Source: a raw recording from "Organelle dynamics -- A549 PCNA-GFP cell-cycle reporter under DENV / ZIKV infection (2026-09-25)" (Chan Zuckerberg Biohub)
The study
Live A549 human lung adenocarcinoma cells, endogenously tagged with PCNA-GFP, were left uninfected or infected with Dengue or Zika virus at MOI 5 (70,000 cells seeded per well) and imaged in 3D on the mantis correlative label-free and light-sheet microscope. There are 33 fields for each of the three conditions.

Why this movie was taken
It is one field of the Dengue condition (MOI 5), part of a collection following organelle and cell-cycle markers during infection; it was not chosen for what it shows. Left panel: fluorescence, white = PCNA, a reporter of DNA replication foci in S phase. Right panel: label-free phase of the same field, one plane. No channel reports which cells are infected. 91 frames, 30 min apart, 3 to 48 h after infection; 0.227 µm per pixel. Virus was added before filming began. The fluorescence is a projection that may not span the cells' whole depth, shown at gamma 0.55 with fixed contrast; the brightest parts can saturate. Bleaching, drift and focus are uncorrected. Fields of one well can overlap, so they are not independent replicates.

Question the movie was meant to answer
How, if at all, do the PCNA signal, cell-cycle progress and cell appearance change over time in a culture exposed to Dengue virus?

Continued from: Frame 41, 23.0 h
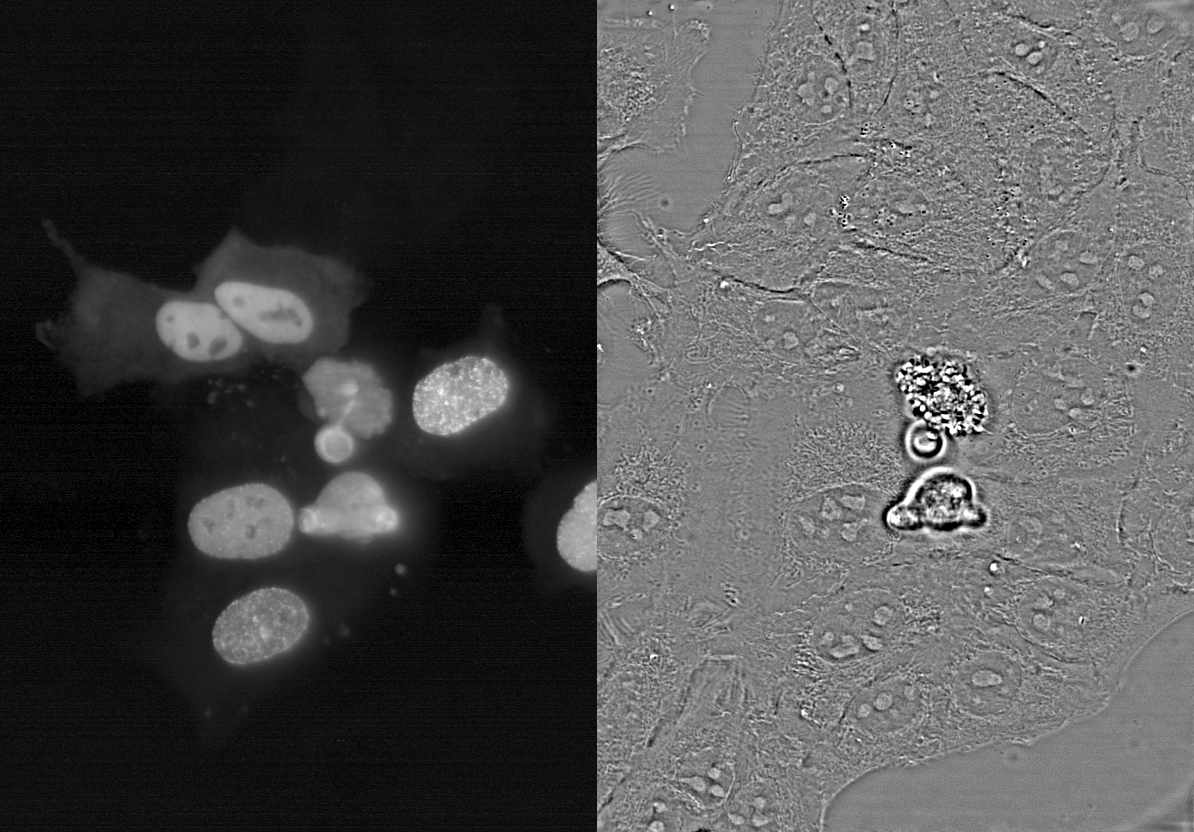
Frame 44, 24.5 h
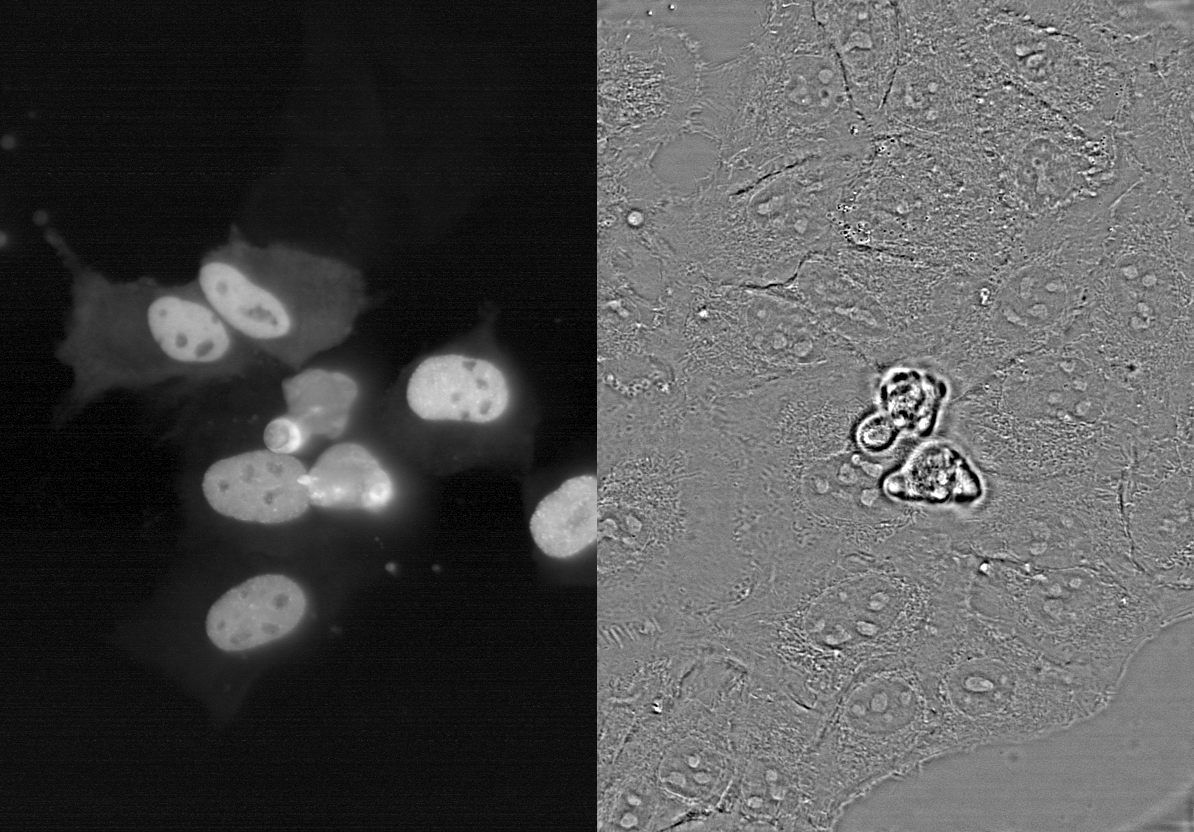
Two more of the older daughters finish S phase, and quickly. The upper-right and lowest labelled nuclei are full of PCNA foci at 23.0 h, but by 23.5 h most foci have given way to a diffuse pool around dark nucleoli, with few specks left by 24.0 h. Their clamps have probably unloaded at the end of replication, after roughly 11 to 13 h in S. The edge nucleus keeps only faint specks and is now as smooth as the upper-right one, so all four daughters have probably left S phase within about 1 h of each other. Neither nucleus that finished first has entered mitosis.

The 14 h daughters remain diffuse 10.5 h after division, longer than the earlier daughters' G1; that could be normal variation.

By 23.5 h the upper dying cell also exchanges fine blebs for larger lobes, and both dying cells retain PCNA. Unlabelled cells are still motile, spreading across the upper-left gap until only a rounded opening remains between them. None of this identifies a Dengue effect.

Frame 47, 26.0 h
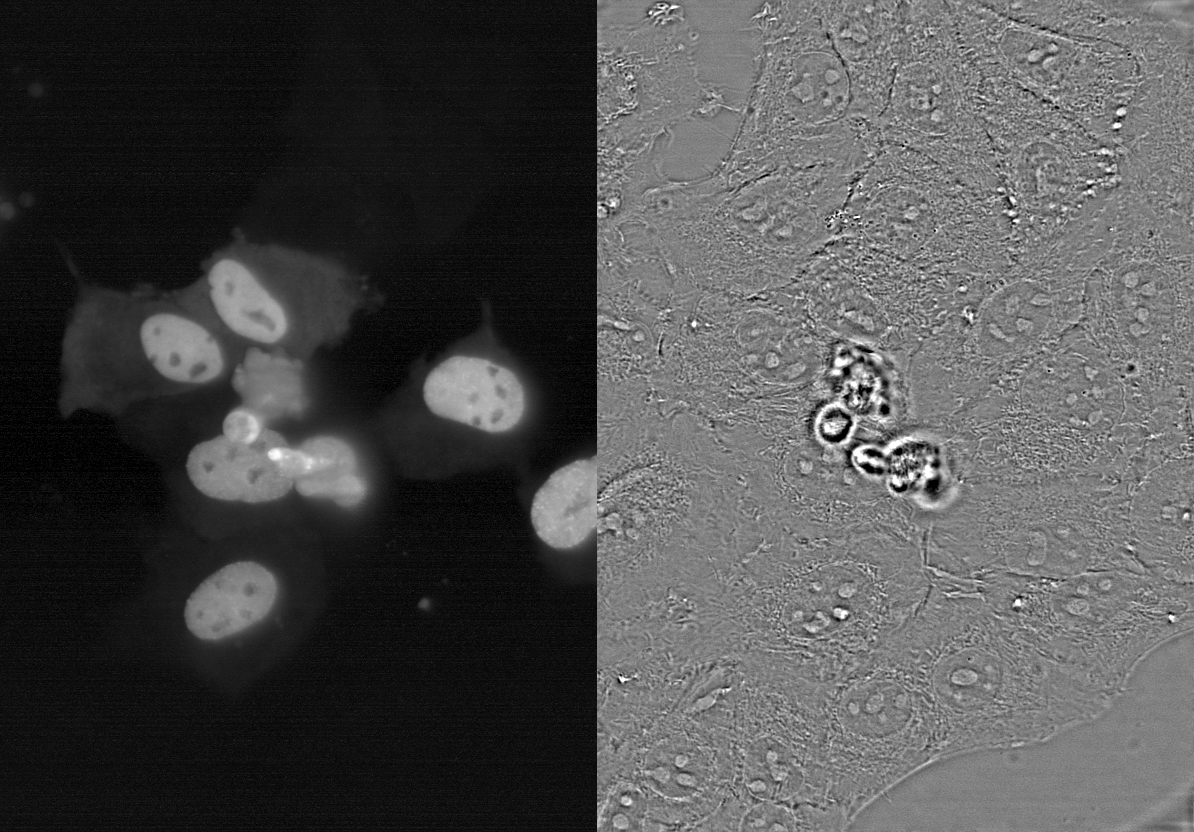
The four older daughters that finished S phase stay in what is probably G2. Their PCNA remains largely diffuse around intact nucleoli, with no rounding or spill into the cytoplasm. The first two to finish have now waited about 3.5 h, against about 2 h of G2 in the two earlier cells. That is not yet unusual: three reporter cells in uninfected fields of the same experiment took about 4.5 to 6 h from losing their foci to mitosis. The 14 h daughters show no foci 12 h after division, longer than the older daughters' G1, but uninfected daughters took about 15 h or more.

The dying cells keep remodelling without rupturing. The lower one stretches a PCNA-rich lobe over its neighbour's nucleus by 25.5 h, while the upper one becomes dimmer and ragged, perhaps from slow protein loss, though focus could contribute. Both still retain PCNA.

Near the upper-left gap, the opening between the spreading cells widens again by 25.5 to 26.0 h, so its closure is not one-way.

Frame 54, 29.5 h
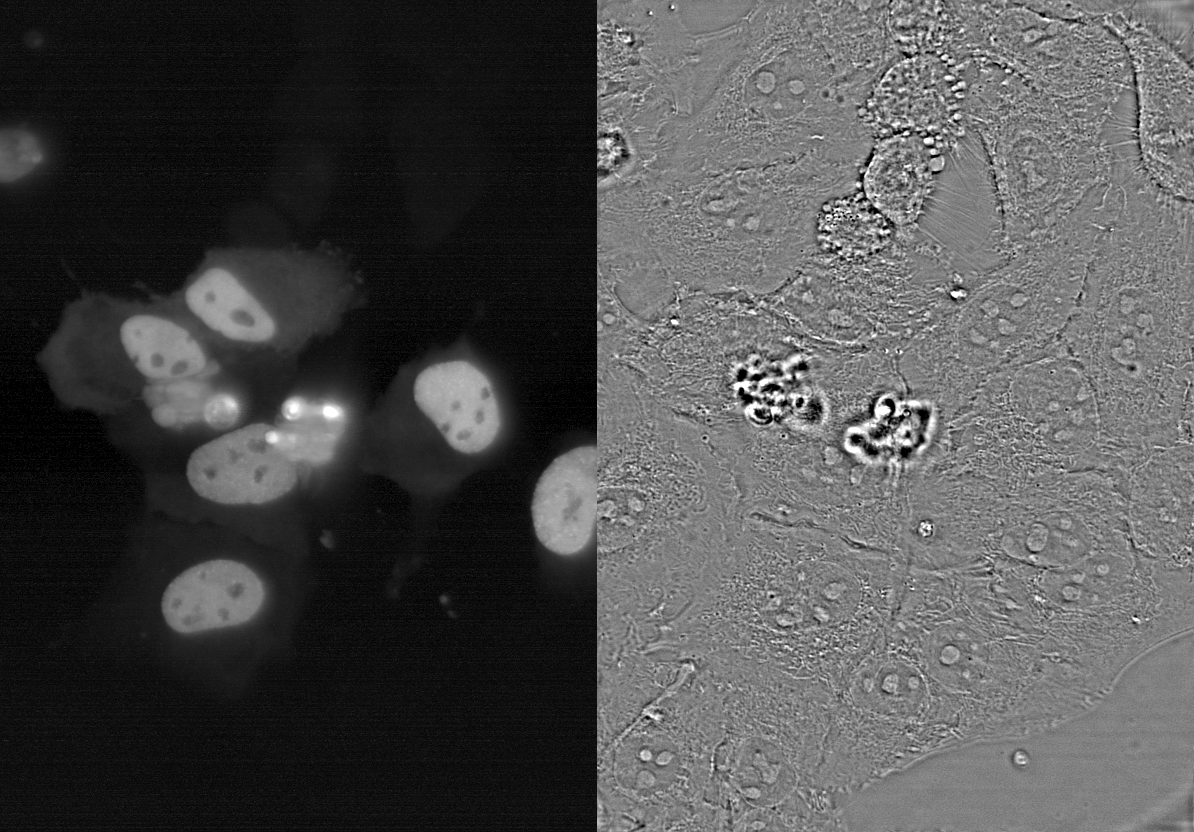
Two scarcely labelled cells in the upper part of the island divide in quick succession, so the virus-exposed culture can still enter and complete mitosis at 29 h. The first is round at 28.5 h and split by 29.0 h, just as its neighbour below rounds on retraction fibres. By 29.5 h both have produced granular, blebbed pairs, forming a chain. Blebbing this soon after division fits cytokinetic cortical contraction better than apoptosis, though they have not yet respread.

The reporter-bearing cells look stalled by comparison. The four older daughters that finished S phase keep diffuse PCNA around intact nucleoli, now about 6 to 7 h without mitosis. That is just beyond the 4.5 to 6 h of G2 in three uninfected reporter cells of the same experiment, so a G2 delay is possible. The 14 h daughters still lack foci after 15.5 h, which uninfected daughters can also do. The dividing neighbours argue against a culture-wide block.

A third PCNA-bearing, blebbed body comes into view at the left border from 27.0 h, probably a dying cell or its remains, so death is not limited to the two fixed-spot cells; where and when it died is not seen. Those two form new PCNA-bright lobes yet still retain PCNA.

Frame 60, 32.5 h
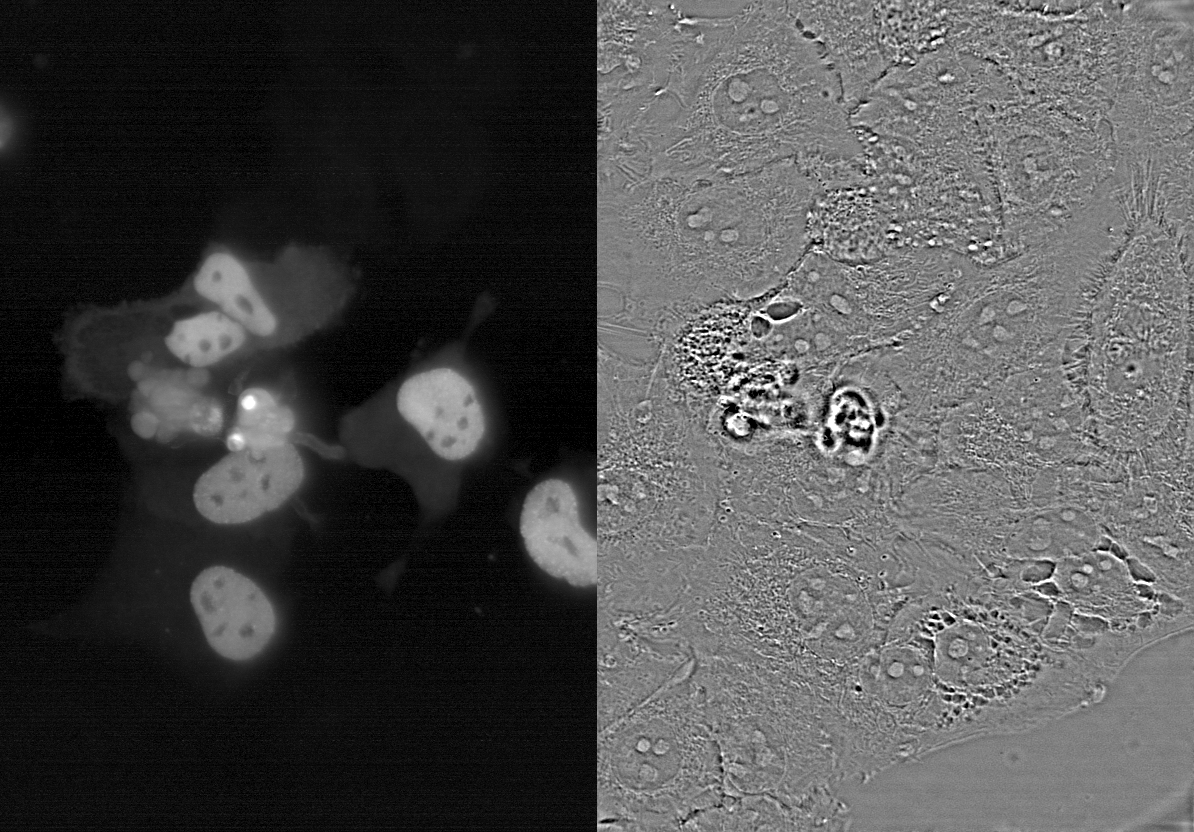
At least three cells abruptly change their cytoplasm, the first new appearance shared by several cells that had not looked abnormal. Two scarcely labelled cells near the lower free edge are involved: one develops dark compartments or openings around its periphery at 31.0 h, the other a ring of smaller ones at 32.0 h. Their nuclei and nucleoli remain intact. The low phase suggests fluid-filled vacuoles, though gaps left by a retracting margin could look similar. By 32.0 h one 14 h daughter follows: its edge pulls back on fibres, its cytoplasm turns granular beside dark vacuole-like spaces, and its nucleus becomes smaller and more angular while keeping PCNA. ER or endosomal swelling is possible, and Dengue is a candidate, but so are phototoxicity and contact with dying cells.

The recent mitotic pairs largely respread, supporting cytokinetic blebbing. Neither the presumed G2 cells, now 8.5 to 10 h without mitosis, nor the focus-free 14 h daughters advance.

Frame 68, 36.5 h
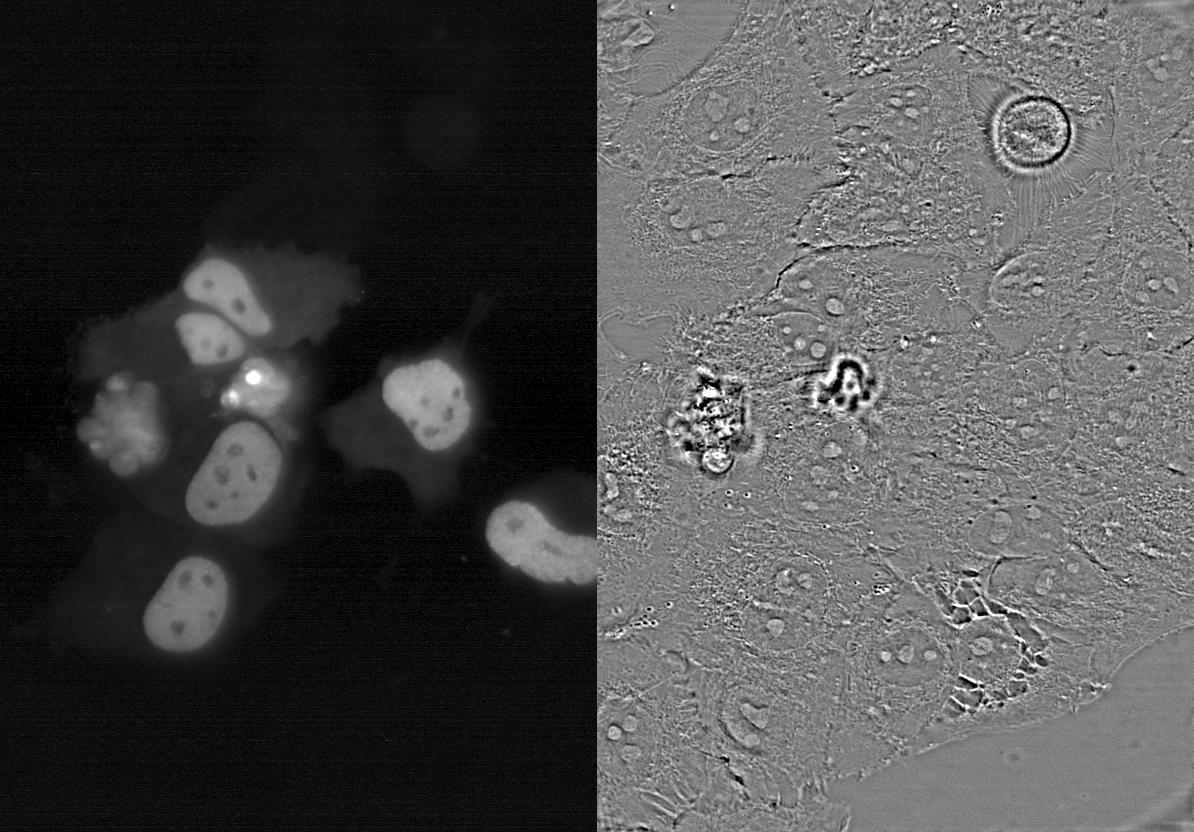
The cytoplasmic change of 31 to 32 h largely reverses in two of the three cells, so by itself it does not commit a cell to death. The affected 14 h daughter respreads: its granular cytoplasm smooths between 34.0 and 34.5 h, the dark spaces beside it narrow and are gone by 35.0 h, and its nucleus loses its angular outline. One lower-edge cell also closes its openings by about 35 h, while its neighbour keeps a more angular network around an intact nucleus. This could be vacuoles resolving or retracted margins resealing. Reversal argues against a steadily progressive cytopathology, but similar compartments appear in another field of the Dengue well and not in three uninfected fields sampled over the same period, so an infection effect stays plausible.

A scarcely labelled cell in the upper part of the island rounds abruptly at 36.5 h on retraction fibres, with faint diffuse PCNA and probable chromosomes inside, so mitotic entry continues.

The presumed G2 cells are now 12.5 to 14 h without mitosis, more than twice the G2 of three uninfected reporter cells, which favours a sustained hold over a short delay. The 14 h daughters, 22.5 h after division, still lack foci, but an uninfected daughter waited at least as long, so a long G1 suffices. The dying cells still retain PCNA.

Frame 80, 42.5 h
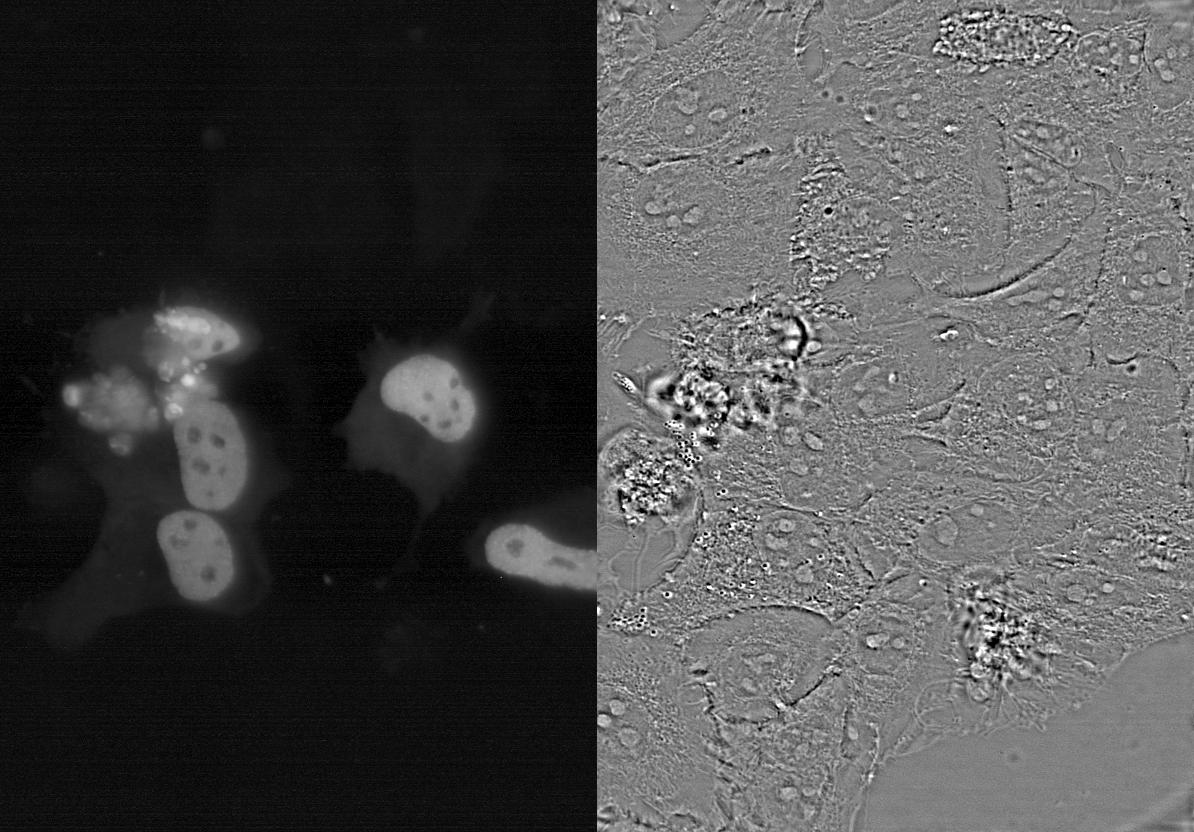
Death now takes further resident cells, while mitosis continues. A scarcely labelled cell at the left field edge is a dark, blebbed mass by 37.5 h, and the lower-edge cell with the angular network contracts by 38.5 h into blebs on retraction fibres. Neither recovers by 42.5 h, so apoptosis is likely.

Between 41.5 and 42.0 h the 14 h daughters also collapse. Their cytoplasm retracts, and by 42.5 h only one nucleus stays distinct, PCNA-bearing and patchy, the other probably shrunken or overlapped. The older dying cell is dragged along, its PCNA now in fragments. These are not replication foci, since they come with contraction.

Scarcely labelled cells still divide: the mitotic cell at the top is split by 37.0 h and a neighbour by 38.0 h. A third, near the lower border, rounds at 41.0 h and at 41.5 h is a dumbbell pinched by a cleavage furrow within long retraction fibres; it has flattened by 42.0 h. The presumed G2 cells have still not entered mitosis. Late Dengue-induced death fits. Phototoxicity alone is less likely, since three uninfected fields filmed the same way show little such death by this time, but a difference between wells is not excluded.

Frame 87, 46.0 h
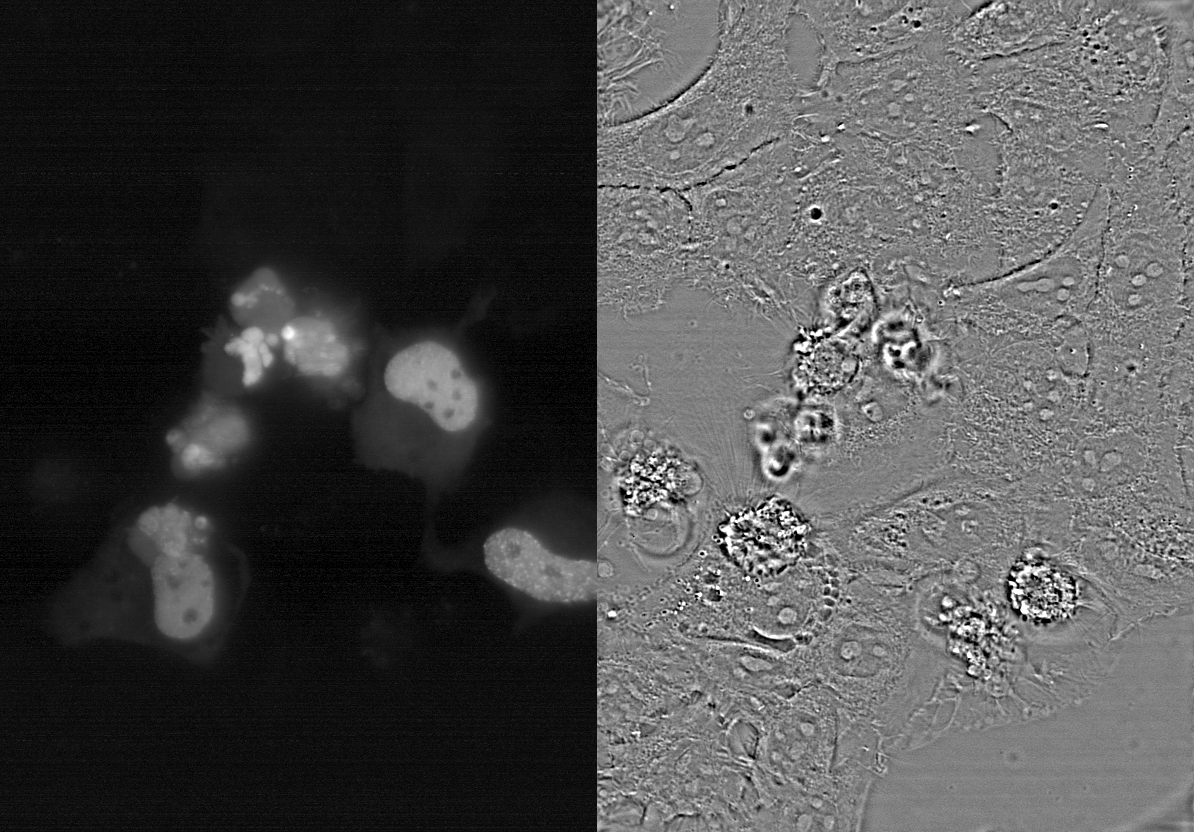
Death now reaches one of the cells presumed held in G2, while the edge nucleus regains PCNA foci and unlabelled neighbours still divide. The upper cell of the stacked pair keeps an intact nucleus through 45.0 h, but by 45.5 h it is a blebbed mass without a distinct nucleus, and by 46.0 h a ball beside its partner. Vacuole-like spaces appear around the pair beforehand. In the surviving partner they also exclude cytoplasmic PCNA, supporting true vacuoles there; its nucleus remains intact.

The dying 14 h daughter shrinks its nucleus, which breaks into PCNA-bright lumps by 46.0 h, fitting apoptotic fragmentation. At the lower free edge a scarcely labelled cell rounds by 45.5 h, either dying or entering mitosis.

Two more scarcely labelled cells round on retraction fibres at 44.5 h, one at the upper left and one at the lower left. The upper shows a probable chromosome plate and by 45.0 h a new border separates two daughters; the lower has flattened by then, so it probably divided too.

The edge nucleus, smooth at 42.5 h, develops many small PCNA foci by 45.0 to 45.5 h without a seen division, while its large neighbour stays smooth, which argues against a field-wide focus change. Re-replication or DNA repair could load PCNA this way. Neither Dengue nor phototoxicity is singled out.

